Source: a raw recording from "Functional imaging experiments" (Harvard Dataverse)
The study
Two-photon imaging of one mushroom body output neuron type per fly (MBON03, MBON04 or MBON22) in 27 tethered Drosophila, each recorded in five 5-min trials: alone, before, during, and 1 h and 2 h after a second fly entered the arena. Flies were single- or group-housed (inferred from file labels); some single-housed flies never met a second fly.

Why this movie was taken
It is the first, alone trial, the control for this fly, 10 min after mounting. The adult female, group-housed (inferred from "gro"), is head-fixed on an air-supported ball. MBON22 (MBON-calyx) neurites express GCaMP6s and tdTomato. Three panels show one field: top, GCaMP6s (green, brighter when calcium rises); middle, GCaMP6s dF/F, black (0 or less) to pale yellow (1 or more), with F0 each pixel's 20th percentile and dim pixels damped; bottom, tdTomato (magenta, calcium-insensitive). Single plane, 300 frames 1.00 s apart, each the mean of 8 raw frames; 0.386 µm/pixel, orientation unknown. No timed stimulus; walking is not shown. Rigidly aligned on tdTomato and smoothed; exposed edges are filled by reflection. Focal drift, deformation and bleaching are uncorrected, so changes shared with tdTomato may not be calcium. The authors excluded the first minute, as laser-scanning onset appeared to affect fluorescence.

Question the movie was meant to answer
With no second fly present, does calcium in MBON22 neurites change over 5 min, and if so where and when?

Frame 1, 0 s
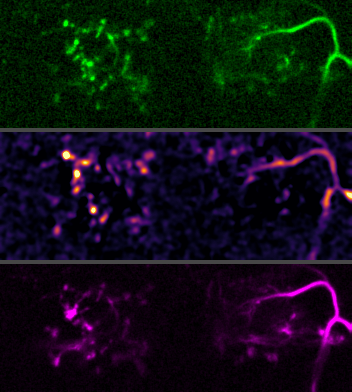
MBON22 is an atypical mushroom body output neuron. Unlike most output neurons, which read Kenyon cells in the lobes, it is known to extend dendrites into the calyx, the posterior pedunculus and the ventral lateral horn, and to send terminals to the crepine on both sides (PMC4273437). In the calyx, projection neurons carrying mainly olfactory input meet Kenyon cell dendrites, so it probably samples activity near the input end of the mushroom body. Its synaptic input and any firing should admit calcium, raising GCaMP6s fluorescence, while tdTomato outlines the cell regardless of activity. With the fly alone and no timed stimulus, the experiment asks what this neuron does spontaneously, for comparison with later social trials.

The plane catches a smooth, thick neurite that forks and tapers into a faint arbor, and, separately, a cluster of bead-like varicosities. The beads look like presynaptic boutons, but which arbor is dendritic or axonal is a guess here. The processes also differ in make-up: some beads and fine neurites are rich in GCaMP6s and poor in tdTomato, while fibres crossing beneath the thick neurite and a few bead clusters are the reverse.

GCaMP6s dF/F is high along the thick neurite, near the fork and in a subset of beads, but this is not activity. tdTomato is also high there, about 1.4 times its trial median in the branch and over twice in the brightest bead, so relative to tdTomato the GCaMP6s signal is low. The tissue's starting depth, before drift and bleaching, probably makes these structures bright.

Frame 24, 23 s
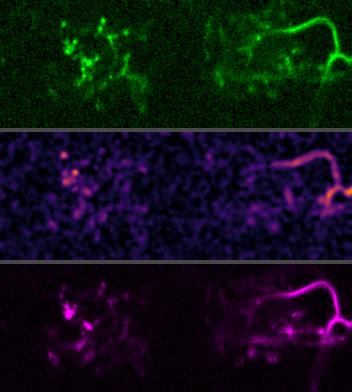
MBON22's GCaMP6s rises over the first 8 s throughout the thick branch, fork, crossing fibres and tdTomato-bright bead clusters, but laser onset may be driving it. Relative to tdTomato, the signal climbs about a third in both the branch and the crossing fibres and clusters, while tdTomato in the branch stays nearly level. A rise shared this widely, starting with the first frame of the scan and falling in the minute the authors excluded, could be a response to the laser, a change in the indicator, or spontaneous input; it cannot be called spontaneous.

The later fall in the thick branch is mostly position. Its dF/F drops by 19 s and is lower at 23 s, but tdTomato there also dims, and the ratio slips only about a tenth from its peak. The crossing fibres and tdTomato-bright clusters do not fall with it.

The GCaMP6s-rich beads carry no separable calcium change. They dim at 12 to 13 s, recover at 15 s and fade again, and tdTomato in the same beads does the same. By 23 s the process descending from the fork has faded too, so the tissue has probably moved through the focal plane.

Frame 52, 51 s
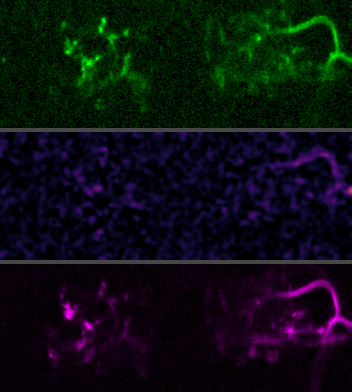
MBON22's calcium probably rises and falls here in the crossing fibres and tdTomato-bright bead clusters rather than in the thick branch. Their GCaMP6s, measured against tdTomato, climbs from about 28 s to a peak at 42 s, some 15 to 20% up on average and more at the brightest tdTomato spot, then falls about a quarter by 51 s. tdTomato in that spot barely changes, so neither focus nor bleaching explains it. A rise and fall over some 20 s suggests input or firing that built up and ebbed, since a brief GCaMP6s transient would usually clear faster. This is still the excluded first minute, so a lingering effect of the laser is possible.

The thick branch looks as if it joins in, with dF/F dipping near 30 s, peaking between 37 and 42 s and low by 51 s. But its tdTomato follows the same course, and the ratio of the two stays within several percent, so those swings are mostly movement through the focal plane. The GCaMP6s-rich beads that are high at 37 to 42 s and near baseline by 51 s likewise gain and lose tdTomato.

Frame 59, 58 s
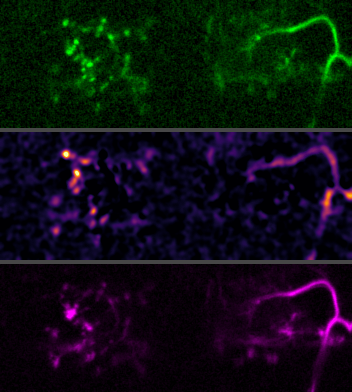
MBON22's neurites mostly move through the focal plane here, while calcium in the crossing fibres and tdTomato-bright clusters stays low. dF/F in the beads, branch and fork is low at 52 s, climbs to 56 s, dips at 57 s and is high again at 58 s. Reversals within a second or two are fast for GCaMP6s, which decays slowly, and tdTomato in the same beads and branch rises and dips with them. The process below the fork fades and returns in tdTomato too, and is bright in both channels at 58 s, while parts of the fine arbor dim in both. That exchange fits brain movement, perhaps from the fly's own movements, better than a cell-wide calcium signal.

The underlying calcium change is slower and nearly hidden. GCaMP6s relative to tdTomato in the crossing fibres and clusters reaches about 80% of its trial median at 55 to 56 s and recovers most of the way by 58 s, so the wave that peaked at 42 s has fully ebbed. The thick branch's ratio dips only slightly, so its calcium probably changes little.

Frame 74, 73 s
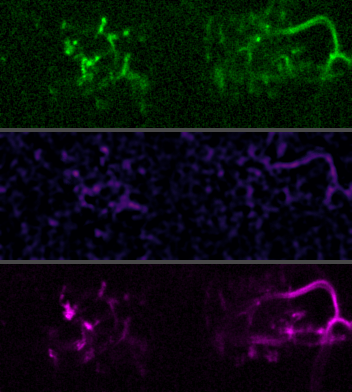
MBON22 probably has a small calcium rise between 60 and 66 s, clearest in the crossing fibres and tdTomato-bright bead clusters. There GCaMP6s relative to tdTomato climbs from about 95% of its trial median to 109% at 65 s, then falls to 82% by 68 s while the brightest tdTomato spot keeps its marker signal. A shared rise over several seconds suggests a brief increase in spontaneous input or firing just past the excluded first minute.

The thick branch is a poorer witness. Its dF/F is higher at 60 to 63 s than at 58 s, but its tdTomato rises as well and the ratio hardly moves, so that gain is mostly better focus.

Beads and branch jump together at 70 s and are nearly flat by 73 s. tdTomato in the branch and descending process rises and falls with them, so movement explains much of this, though the crossing fibres and clusters also show a brief recovery in their ratio around 70 s. By 73 s, the main branch is dimmer in tdTomato and the descending process very faint. The same high-dF/F beads recur at 58 and 70 s and follow their tdTomato, which reflects a recurring tissue position rather than repeated bouton activation.

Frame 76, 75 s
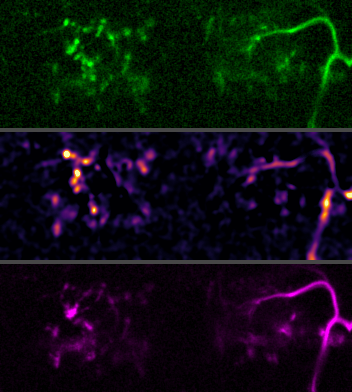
MBON22's tissue snaps back to its earlier position in the focal plane, so this abrupt rise is not good evidence of renewed firing. Beads and main branch stay near baseline through 74 s, then dF/F jumps within one frame to near the top of the scale in several beads and in the process descending from the fork. That process also reappears strongly in tdTomato, while the fibres crossing beneath the main branch fade and some bead profiles are exchanged. Calcium could rise this fast, but it would not change which structures the calcium-insensitive marker shows.

The baseline probably exaggerates the effect: a neurite often out of plane has a low F0, so its return looks like a large transient. The bend of the main branch, visible in tdTomato throughout, gains only modestly. Some bouton calcium may be added, but it cannot be separated here. The sudden shift probably reflects the fly moving or straining, as tethered flies often do.

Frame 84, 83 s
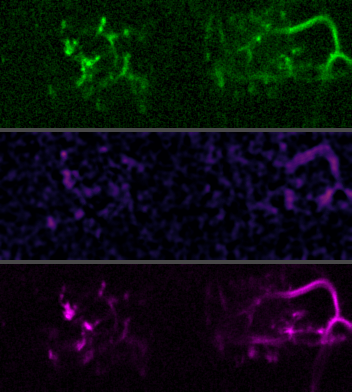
MBON22 probably has a modest calcium rise from 77 to 82 s, shared by the thick branch, crossing fibres and tdTomato-bright bead clusters, while its tissue slides out of the 75 s position. In the branch, GCaMP6s relative to tdTomato gains about 15% over these seconds; in the crossing fibres and clusters it gains over a quarter. Structures far apart in the field change together, and tdTomato at the brightest crossing spot stays level, so a brief increase in spontaneous input or firing explains this better than a depth change.

The GCaMP6s-rich beads behave differently. From 75 to 80 s their dF/F does wane, but tdTomato in those beads and in the process descending from the fork fluctuates too, and the bead ratio shows no clear fall. Their change therefore probably follows focus rather than falling bouton calcium.

By 83 s, dF/F in beads and branch has dropped abruptly. tdTomato dims in both, with elongated bead profiles and a fainter far end of the branch, as at 73 s, so movement causes most of that drop; the ratio in the branch and clusters has fallen only slightly from its 82 s peak.

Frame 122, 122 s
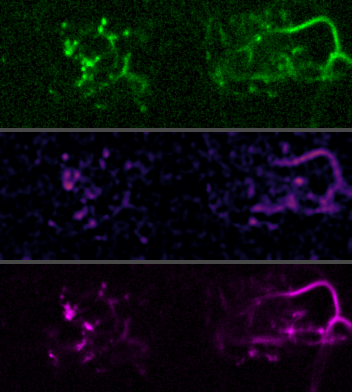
MBON22's calcium falls to a long trough and then recovers in repeated waves, the clearest spontaneous activity so far. GCaMP6s relative to tdTomato drops from 84 to 86 s and stays about a quarter low until 95 s in the crossing fibres, fork and tdTomato-bright bead clusters, and about an eighth low in the thick branch. It recovers to a peak of about 120% of the trial median near 103 s, falls abruptly to about 67% at 113 s, and is back to 112% at 116 s and 125% at 120 s. The brightest crossing spot keeps nearly constant tdTomato throughout. Because far-apart processes rise and fall together without their marker, these are probably changes in calcium, driven by shared input or by firing that spreads through one cell.

Depth changes disguise the waves. At 97 s the branch regains dF/F mainly because its tdTomato brightens. At 103 and 120 s the branch dims in tdTomato as the crossing fibres sharpen, so its dF/F looks low while its ratio is in fact raised. At 113 s the branch is crisp and looks active, yet its ratio is low and the crossing fibres are dark. The branch dF/F maximum near 116 s combines real recovery with better focus. By 122 s all these structures remain modestly raised. Whether MBON22 fired remains unresolved.

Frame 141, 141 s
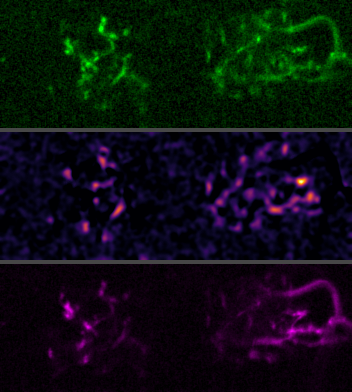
MBON22's calcium dips near 126 s and then stays raised from 134 to 140 s, while its tissue swings between depth extremes. GCaMP6s relative to tdTomato in the crossing fibres, fork and tdTomato-bright clusters falls from about 113% of its trial median at 122 s to 83% at 126 to 127 s, recovers within two seconds, and holds near 120% from 134 to 139 s. The thick branch follows with smaller changes. A plateau lasting several seconds suggests sustained spontaneous input or firing, and it explains why branch and crossing fibres are raised together at 135 s.

The movement adds larger apparent changes. At 125 s the descending process and fork reach high dF/F with several beads, but that process and those beads also return in tdTomato, repeating the 75 s position. By 141 s the reverse holds: the main branch dims in both channels and its dF/F is at or below zero, while the crossing fibres and fine arbor sharpen in tdTomato. The branch's ratio is still slightly raised then, so its calcium has not collapsed; it has left the plane. The bright crossing fibres at 141 s therefore probably combine waning calcium with better focus.

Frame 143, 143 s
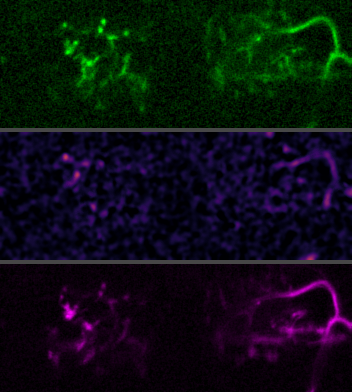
MBON22's tissue swings back from the 141 s depth extreme within two seconds, so the apparent transfer of activity from crossing fibres to main branch is mostly an exchange of neurites. The branch and fork brighten and sharpen in both GCaMP6s and tdTomato, and the process descending from the fork returns, while the crossing fibres and fine arbor blur and fade. Measured against tdTomato, GCaMP6s in the branch and crossing fibres changes by only about 5%, drifting down toward its trial median, so the calcium raised a few seconds earlier is ebbing rather than moving between compartments.

By 143 s the branch is crisp in tdTomato, yet its dF/F is only modest and most beads sit near baseline. Good focus alone therefore does not produce high dF/F. The stronger bead signals at 75 and 125 s came with stronger tdTomato in the same beads, so they are not good evidence of bouton calcium.

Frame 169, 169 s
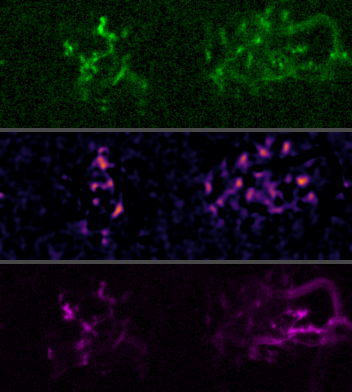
MBON22's calcium ebbs and returns twice here, at times its dF/F does not show. GCaMP6s relative to tdTomato falls from 144 s to about 82% of its trial median at 147 s in the crossing fibres, fork and tdTomato-bright clusters, rises to about 110% at 154 s, drops again by 157 s, and reaches about 119% at 163 s before sinking to about 90% by 166 to 169 s. The thick branch follows with smaller steps. These waves are shared by distant processes while the brightest crossing spot keeps its tdTomato, so they suggest repeated waxing and waning of spontaneous input or firing.

The conspicuous rise of the main branch from 143 to 152 s is mostly focus: its tdTomato brightens by about a third, as much as its GCaMP6s. The two GCaMP6s-rich beads that brighten at 152 s gain tdTomato too. Some calcium does return between 147 and 154 s, but the branch's own share is only about a tenth.

The 163 s peak comes as the branch dims in tdTomato and the crossing fibres sharpen, so the branch looks quiet while its calcium is slightly raised. By 169 s the branch is faint in both channels and its dF/F is at or below zero, while arbor spots and different beads are high. This repeats the 141 s view, so that apparent activation is mostly neurites entering the plane.

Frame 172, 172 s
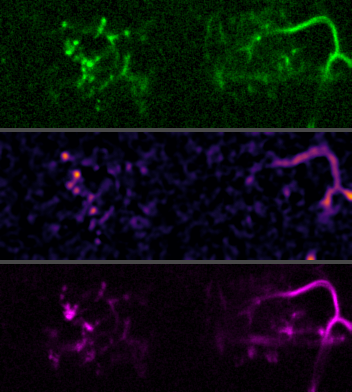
MBON22's tissue probably jumps from one depth extreme to the other between 171 and 172 s, so the apparent switch of activity from fine arbor to main branch is again mostly an exchange of neurites. At 170 s the tissue moves only partway: the branch brightens slightly in both channels while arbor spots weaken, and by 171 s this has reversed. Within the next frame, the branch and fork become bright and crisp in tdTomato, the descending process returns, and the crossing fibres blur. Bead profiles are exchanged too. A movement by the fly is a likely cause, though walking is not shown.

GCaMP6s dF/F is now moderate along the branch and higher in both fork arms and at the far end of the descending process. The descending process is often out of plane, so its low F0 probably exaggerates that gain. Some calcium elevation in the branch is possible, but its tdTomato rises strongly too, so this frame cannot establish it.

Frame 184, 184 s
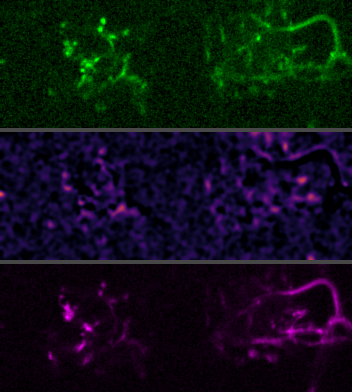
MBON22's calcium falls to a clear trough near 178 s and recovers before its tissue moves. GCaMP6s relative to tdTomato in the crossing fibres, fork and tdTomato-bright clusters drops from its trial median at 172 s to about 70% at 178 to 179 s, then returns to about 106% at 183 s; the thick branch falls and recovers by nearly a fifth. The brightest crossing spot keeps its tdTomato, so this looks like a real lull in spontaneous input or firing lasting several seconds.

Branch dF/F gives the wrong timing. It is near baseline at 174 and 176 s and looks better at 178 and 180 s, but branch tdTomato brightens by about a quarter over those seconds, and the two beads that recover also follow their tdTomato. The branch is thus crisp and modestly bright just when its calcium is lowest.

By 182 s the branch is dimmer in tdTomato, so movement has begun. At 184 s the crossing fibres and fine arbor sharpen in both channels and arbor spots gain dF/F. The branch has a raised upper edge beside a strip at or below baseline, which indicates displacement rather than calcium splitting across one neurite. Background rises in both channels in areas without neurites, so the widespread increase is not MBON22 activity.

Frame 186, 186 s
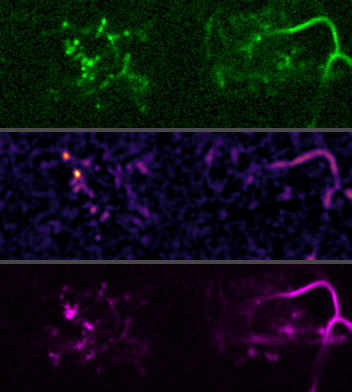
MBON22's tissue swings back from the partly shifted position of 184 s, so the apparent return of activity in its main branch is refocusing; its calcium is in fact a little lower. At 185 s dF/F is almost flat, and branch tdTomato looks broad and smeared, which suggests movement within the averaged frame rather than a brief silencing of the neuron. By 186 s the branch and fork are crisp and much brighter in tdTomato, the descending process is clearer, and the crossing fibres fade. Relative to tdTomato, GCaMP6s slips by about a tenth over these two seconds in the branch, crossing fibres and tdTomato-bright clusters, so the recovery seen at 183 s was brief. The raised background also subsides in both channels.

Branch dF/F is now moderate, much as at 172 s. Two GCaMP6s-rich beads are near the top of the scale, although the main tdTomato bead clusters change little. tdTomato in those two beads rises sharply with their GCaMP6s, so they have probably moved into the plane, and a low F0 exaggerates the jump. Local bouton calcium is not needed to explain it.

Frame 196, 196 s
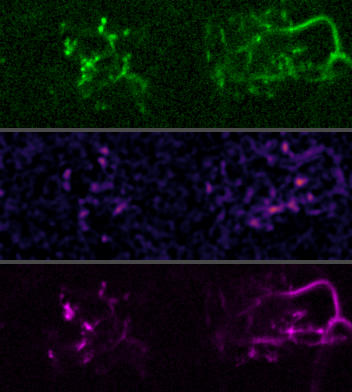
MBON22's calcium rises between 187 and 193 s in the thick branch, crossing fibres and tdTomato-bright clusters, and stays modestly raised as the tissue slides toward the fine-arbor extreme. GCaMP6s relative to tdTomato climbs from about 85% of its trial median to about 112% in the crossing fibres and clusters, and by about a sixth in the branch, while tdTomato at the brightest crossing spot stays level. Branch and crossing fibres are visible together at 193 to 194 s, and their joint elevation probably reflects this shared calcium, a return of spontaneous input or firing after the preceding lull.

The quick changes around it are movement. At 188 s the branch and beads fall while the descending process fades in tdTomato; by 189 s both return, too fast for silencing and renewed firing. The two beads that were bright at 186 s reappear only weakly at 189 s and follow their tdTomato rather than a slow indicator decay.

From 194 to 196 s, branch dF/F wanes as arbor spots and crossing fibres sharpen. The branch dims in tdTomato too, and its ratio holds, so its calcium has not fallen; it is leaving the plane.

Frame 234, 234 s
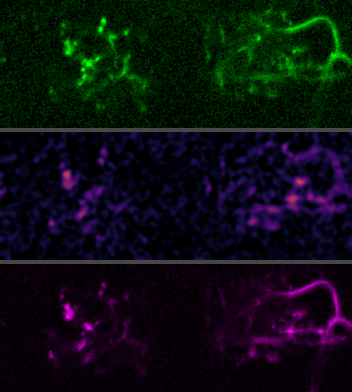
MBON22 shows two clear calcium rises here, from 210 to 218 s and again from 229 s, the second the strongest so far. GCaMP6s relative to tdTomato in the crossing fibres, fork and tdTomato-bright clusters sits near or above its trial median around 200 s, dips at 207 s, jumps to about 130% at 211 s and stays near 120% to 218 s. It ebbs to about 85% at 222 s, recovers, and then climbs from 98% at 228 s to a peak near 135% at 231 to 233 s, still about 126% at 234 s. The thick branch rises with both waves. Rises of a few seconds shared by far-apart processes probably reflect bouts of spontaneous input or firing.

Depth changes alter how this looks. At 215 s the branch dims in tdTomato and its dF/F is flat, as at 141 and 169 s, so arbor spots look strong partly because they have entered the plane; but the crossing fibres' calcium is truly high, and so is the branch's when judged against its marker. The near-flat view at 221 s marks the start of a real ebb.

At 234 s, dF/F is raised together in the branch, fork, crossing fibres and tdTomato-bright bead clusters, while tdTomato differs little from 228 s. That view favours calcium over a focal shift.

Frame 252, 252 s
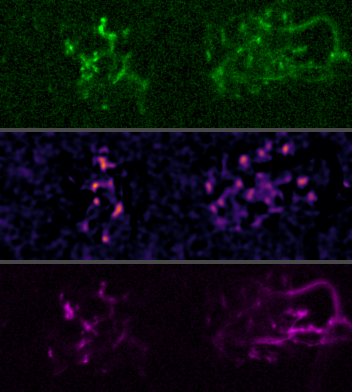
MBON22's calcium wanes from its 231 to 233 s peak into a deep trough, before its tissue moves to the fine-arbor extreme. GCaMP6s relative to tdTomato in the crossing fibres, fork and tdTomato-bright bead clusters eases to 236 s, rebounds to about 125% of its trial median at 238 s, falls to about 76% by 243 s and reaches 70 to 75% at 249 to 251 s. The thick branch declines with them, by about a quarter between 234 and 246 s. tdTomato shows much the same branch and clusters at 234, 240 and 246 s, so this gradual shared decline is strong evidence of falling calcium, probably as spontaneous input or firing ebbed. The rebound within the decline suggests a second, smaller bout rather than one smooth decay.

The crisp branch at 243 s does not contradict this: its tdTomato brightens and the descending process sharpens, a brief depth shift, while its ratio is already low.

The flat view at 249 s is a genuine low. By 252 s the branch fades in both channels, the crossing fibres sharpen in tdTomato and bead profiles change, so the bright dF/F spots in arbor and beads are mostly neurites entering the plane, exaggerated by low F0, while calcium in the branch and crossing fibres stays low.

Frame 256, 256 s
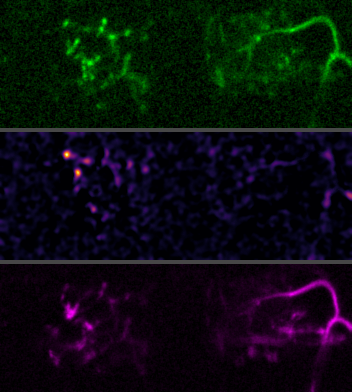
MBON22's calcium stays low here while its tissue drifts out of the fine-arbor position and then shifts quickly to the other depth extreme. GCaMP6s relative to tdTomato in the branch, crossing fibres and tdTomato-bright clusters holds near 80 to 90% of its trial median from 252 to 256 s with no clear trend. Arbor spots and beads keep their dF/F at 253 s and fade through 254 and 255 s as the main branch brightens in tdTomato, so their fading is explained by neurites leaving the plane. By 256 s the branch and fork are crisp, the descending process has returned and the crossing fibres are blurred.

The sharply focused branch nevertheless stays close to baseline dF/F, with modest gains mainly in the fork arms. The low ratio confirms that this is low calcium, a continuation of the lull that set in by 249 s, rather than an effect of slow bleaching, which would not lower GCaMP6s against tdTomato this quickly.

Two beads are near the top of the scale at 256 s, but tdTomato in those beads jumps too and their profiles change, so displacement onto low-F0 pixels is likelier than isolated bouton activation.

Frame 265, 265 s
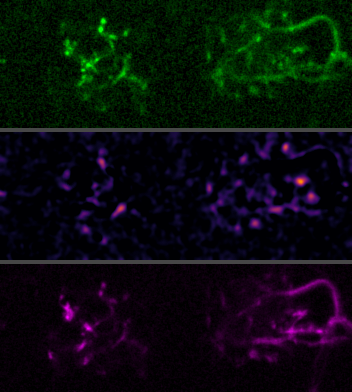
MBON22's calcium recovers from its long trough, rising between 257 and 262 s even as its tissue moves back toward the fine-arbor depth extreme. GCaMP6s relative to tdTomato in the crossing fibres, fork and tdTomato-bright clusters climbs from about 80% of its trial median at 256 s to about 112% at 261 to 262 s, and the thick branch gains about a quarter. At 261 s the branch and crossing fibres are raised together while tdTomato differs little from 259 s. A shared rise over several seconds, far from any change in the marker at the brightest crossing spot, suggests that spontaneous input or firing returned.

Movement accounts for other changes. By 257 s the main branch dims in tdTomato, and the two GCaMP6s-rich beads that were bright at 256 s have lost both GCaMP6s and tdTomato, so they were displaced rather than silenced. The tissue partly returns by 259 s.

From 262 to 265 s, branch dF/F wanes as its tdTomato dims, although its ratio stays high; it is leaving the plane. Arbor spots strengthen as their profiles sharpen in tdTomato, and the branch keeps a raised upper edge beside a flat strip, as at 184 s. Crossing-fibre and cluster calcium dips briefly near 264 s and is partly recovered by 265 s.

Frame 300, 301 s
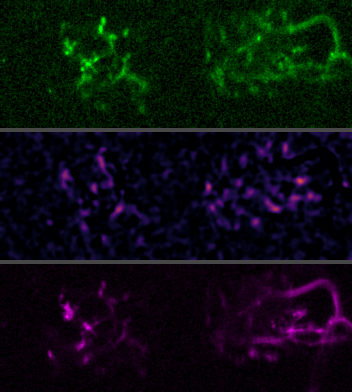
MBON22's calcium keeps rising and falling to the end of the trial, hidden beneath changes of depth. GCaMP6s relative to tdTomato in the crossing fibres, fork and tdTomato-bright clusters peaks near 120% of its trial median at 268 s, falls to about 73% at 277 s, returns to just above the median by 280 to 285 s, ebbs to about 86% at 291 s and is raised again from 297 s. The thick branch shares the 268 s peak and the fall to 277 s. The modest gain of arbor and beads at 284 s and their lower level at 289 s therefore include some real calcium.

Depth still shapes the view. Arbor spots and several beads are high at 271 s as the main branch dims and blurs in tdTomato. At 277 s the branch is brighter and crisp, yet its dF/F is modest, because calcium is at a trough. At 301 s the branch looks flat mainly because it has slowly lost some 40% of its tdTomato signal since the first minute, through drift or bleaching; judged against tdTomato its calcium is slightly raised.

Over the whole trial, MBON22 processes show recurrent shared calcium waves lasting several seconds, with the strongest peak near 232 s and the deepest troughs near 90, 113, 178 and 250 s. No sustained activation is established, and whether MBON22 fired remains unresolved.

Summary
MBON22 has dendrites in the mushroom body calyx, posterior pedunculus and lateral horn, and terminals in the crepine (PMC4273437), so it probably samples activity near the input end of this circuit. Synaptic input and firing should admit calcium and raise GCaMP6s, while tdTomato shows which neurites are in plane. The tissue repeatedly changed depth: the descending process entered the plane at 75 and 125 s, and the thick branch faded at 141, 169, 252 and 271 s as fine arbor and different beads appeared. These exchanges explain most large dF/F jumps. Measured against tdTomato, slower calcium waves remain, shared by the branch, fork, crossing fibres and tdTomato-bright bead clusters. They peaked near 104, 120, 134 to 139, 163, 193, 215, 232 and 268 s, with troughs near 90, 113, 126, 147, 178, 222, 250 and 277 s. A second set of processes, the GCaMP6s-rich beads and fine arbor, kept a nearly constant ratio. The branch also slowly lost about 40% of its tdTomato signal, so its late dF/F understates calcium.

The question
Yes. Without a second fly, calcium in what are probably MBON22 neurites changes throughout the 5 min. After the first minute, GCaMP6s relative to tdTomato mostly ranges from about 0.75 to 1.2 times its median in the tdTomato-rich processes, with smaller changes in the branch. Widely separated processes change together with no detectable lag at one frame per second (correlation about 0.9 between the two sides of the field), and similar fluctuations occur in this fly's next two trials, so they are not peculiar to being alone. The best single example is the rise from 228 to 233 s and the fall by 246 s, when tdTomato hardly changed. The branch's rise at 143 to 152 s is mostly focus. High dF/F at 0 s reflects tissue position, and the rise over the first 8 s may be laser onset. Firing remains unresolved.

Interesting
1. Two sets of processes differ both in the balance of the markers and in activity: tdTomato-rich ones fluctuate by about 15% and GCaMP6s-rich ones by about 4%. They could be two labelled cells, or compartments of one cell that sort the proteins and admit calcium differently. I am confident of the split, not its cause. Single-cell labelling and tracing, with antibody staining for each protein, would test it.

2. The shared waves last several seconds and recur irregularly, which could indicate shifting input from calyx or lateral horn, changing internal state, or firing that spreads through the cell. My confidence that they are calcium is high, in their source low. Imaging alongside walking records and electrophysiology, with Kenyon cells or projection neurons silenced, would identify it.

3. The tissue revisits similar depths in abrupt jumps and slower slides. Body movement or muscle contraction near the brain could drive this. The calcium waves do not follow the main depth change, so they are not simply its by-product. Synchronised behavioural video with fast volumetric imaging, then muscle immobilisation, would identify the source.

